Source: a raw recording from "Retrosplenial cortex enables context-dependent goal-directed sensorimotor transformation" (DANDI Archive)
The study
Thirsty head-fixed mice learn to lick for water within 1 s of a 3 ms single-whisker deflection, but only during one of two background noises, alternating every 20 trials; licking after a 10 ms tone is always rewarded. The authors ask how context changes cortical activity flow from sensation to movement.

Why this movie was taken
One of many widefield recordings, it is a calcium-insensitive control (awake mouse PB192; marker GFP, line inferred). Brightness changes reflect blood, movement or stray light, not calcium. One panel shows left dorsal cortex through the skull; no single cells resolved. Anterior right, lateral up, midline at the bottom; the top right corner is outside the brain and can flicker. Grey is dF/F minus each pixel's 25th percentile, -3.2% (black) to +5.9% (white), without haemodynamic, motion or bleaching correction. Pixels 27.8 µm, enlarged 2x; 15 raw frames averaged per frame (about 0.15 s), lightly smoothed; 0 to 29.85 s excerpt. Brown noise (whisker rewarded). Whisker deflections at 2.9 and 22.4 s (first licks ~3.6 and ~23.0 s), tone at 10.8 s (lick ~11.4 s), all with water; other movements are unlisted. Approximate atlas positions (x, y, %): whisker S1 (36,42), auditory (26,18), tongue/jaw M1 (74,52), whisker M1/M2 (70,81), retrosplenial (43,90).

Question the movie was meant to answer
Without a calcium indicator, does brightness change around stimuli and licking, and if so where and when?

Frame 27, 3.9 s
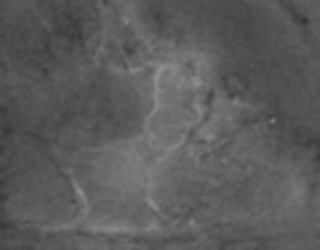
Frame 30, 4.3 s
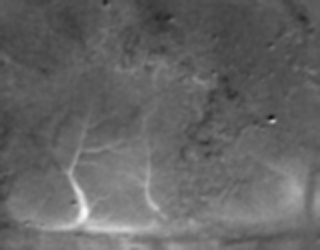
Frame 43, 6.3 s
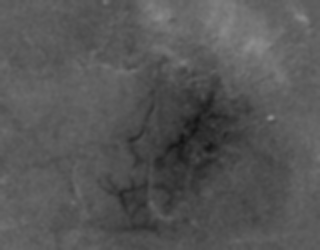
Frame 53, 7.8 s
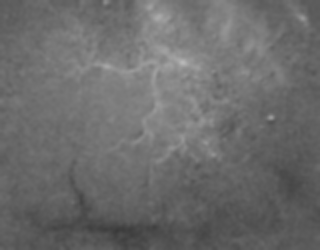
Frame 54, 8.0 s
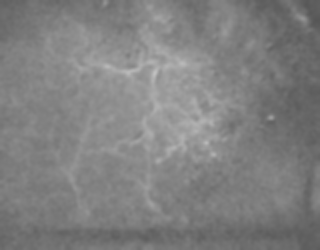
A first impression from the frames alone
One vessel line reverses sign across trials: dark in trial 1, bright while its neighbours dilate in trials 2 and 3. Seen: a line in this position is dark at 0.9-3.9 s and very dark at 5.1-6.3 s, as part of the first dilating tree. At 13.1, 15.0-15.3 and 26.4 s a line along nearly the same course is bright beside dark branches. By 28.1-29.9 s it is bright and surrounded by a haze with fine side branches. Inference: the vessel may narrow or lose blood step by step over 30 s, so its local supply changes from sharing the licking-linked dilation to opposing it. Local constriction beside dilation, or diversion of blood to the medial territory, are possible. It could also be two parallel vessels, an arteriole and a vein, taking turns. The growing haze suggests that connected small vessels lose blood too.

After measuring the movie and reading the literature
Two parallel vessels, not one that reversed sign
A line that seemed to switch from joining the lick-linked darkening to opposing it is really two neighbouring blood vessels in one mouse: one darkened after all five licks examined, as a widening artery would, while the other wandered slowly between dark and bright.

The first reader saw a vessel line go from sharing the lick-linked dilation to opposing it. The pixels show two vessels. Between whisker cortex and tongue/jaw motor cortex lie a curved branch, A, and a straighter line, V, about 0.1-0.27 mm apart where they run together. Fitting both in every frame, two independent traces explain 40% of the ridge variance against 23% for one joint trace; in a second session of this mouse the figures are 23% and 7%. This holds in 2 of 2 movies of one mouse.

A darkens after 5 of 5 licks in these two movies, with no change of sign. In a GFP animal this means more light absorbed, so a dilating pial arteriole is the simplest reading, though untested. A also darkens once without a listed event in the second session, so licking is not its only trigger.

V truly turns from dark to bright. It is dark before the first lick, still moderately dark at 5-6.5 s, bright by 12-15 s, slightly dark again at 21-24 s and bright at the end. Most of the change is over by about 9 s, and the second session has no such trend, so a step-by-step loss of supply is not supported. The very dark line at 5-6 s is mostly A with a smaller part from V.

Does V oppose licking? My tests disagree. In the joint fit V rises after 5 of 5 licks. Measured against only the flank away from A, the mean rise is 0.19%, p = 0.26, and a similar line in PB191 rose after one of two licks examined. I leave it undecided. What matters for the claim is that V's response in trial 1 has the same direction as in trials 2 and 3: the baseline moved, the response did not reverse.

Could processing have made this? Averaging 15 frames and smoothing could blur the pair into one line for the eye, but cannot create two positions. The 25th-percentile subtraction decides what counts as dark or bright, and a 30 s excerpt makes a slow wander look like a one-way change. Movement contributes to both traces, but V's profile is symmetric when strong and most of its slope survives motion regression.

Different behaviour of pial arteries, veins and dural vessels in awake mice is published; the nearest paper opened is PMC4181491, with PMC11931294. The source paper's GFP panels are, by caption and Methods, trial-averaged maps, and no passage found treats single vessels. V's type and the cause of its wander, including a wobble near 0.4-0.55 Hz, remain untested.

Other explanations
1) One vessel narrowing or losing blood step by step, changing from sharing to opposing the dilation: about 3%. For: V moves from -0.76 to +1.02 and is still dark at 5-6.5 s. Against: V rises after lick 1 as after licks 2 and 3, it dips again at 21-24 s, no trend in the second session, and the dilating line is A.
2) Motion artefact as the cause of the sign change: about 3%. For: the speck proxy explains 16% of V and 32% of A. Against: symmetric profile, agreement of V's halves, most of the slope survives.
3) Baseline or display alone: about 1%. The 25th-percentile subtraction sets where zero lies but cannot make a change over time or two positions.
4) Blood diverted from V's territory at licking: cannot be excluded as a small effect given a check, but it would be in every trial, not a reversal; about 5%, not exclusive of the two-vessel account.
Identity of V, separately and by judgement: vein about 50%, dural vessel about 40%, second arteriole about 10%.

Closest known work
Nearest: PMC4181491 (opened, a meeting abstract): in awake mice 29 dural vessels constricted in locomotion, 8 did not respond and 3 dilated, while all pial vessels dilated, arteries fast and veins slowly. Same: neighbouring vessel classes behave differently during movement. Differs: locomotion, measured diameters; here licking, brightness only, class unproven.
PMC11931294 (opened, passages): draining and meningeal veins lose haemoglobin early in locomotion while pial artery and vein gain. Differs: spectroscopy, locomotion.
PMC12119086 (opened, passages): GFP brightness correlates inversely with vessel cross-section. Differs: other behaviours, no vessel pair followed.
PMC12361817 (opened, passages): vasomotion at 0.05-0.25 Hz, strongest in arterial walls, weakest in veins. Differs: laser speckle.
PMC11023696 (opened, passages): vessel shadow imaging. Differs: visually entrained.
PMC4764666 (full dural-vessel paper): not openable.
Left as new: only this local example, with licking in one mouse.

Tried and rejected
Progressive constriction across trials: rejected.
My first view that V's lick-time rise is mostly flank contamination: weakened by the joint fit; left undecided.
My first view that V is neutral at 5-6.5 s: corrected to still dark (-0.43).
V following A with a fixed lag: 1.95 s in one session, 0.0 s in the other, so dropped.
First ICA maps of the other movies were blank (display scaling); redone in a check.
Raw frames, other trials and cross-trial registration were not available.

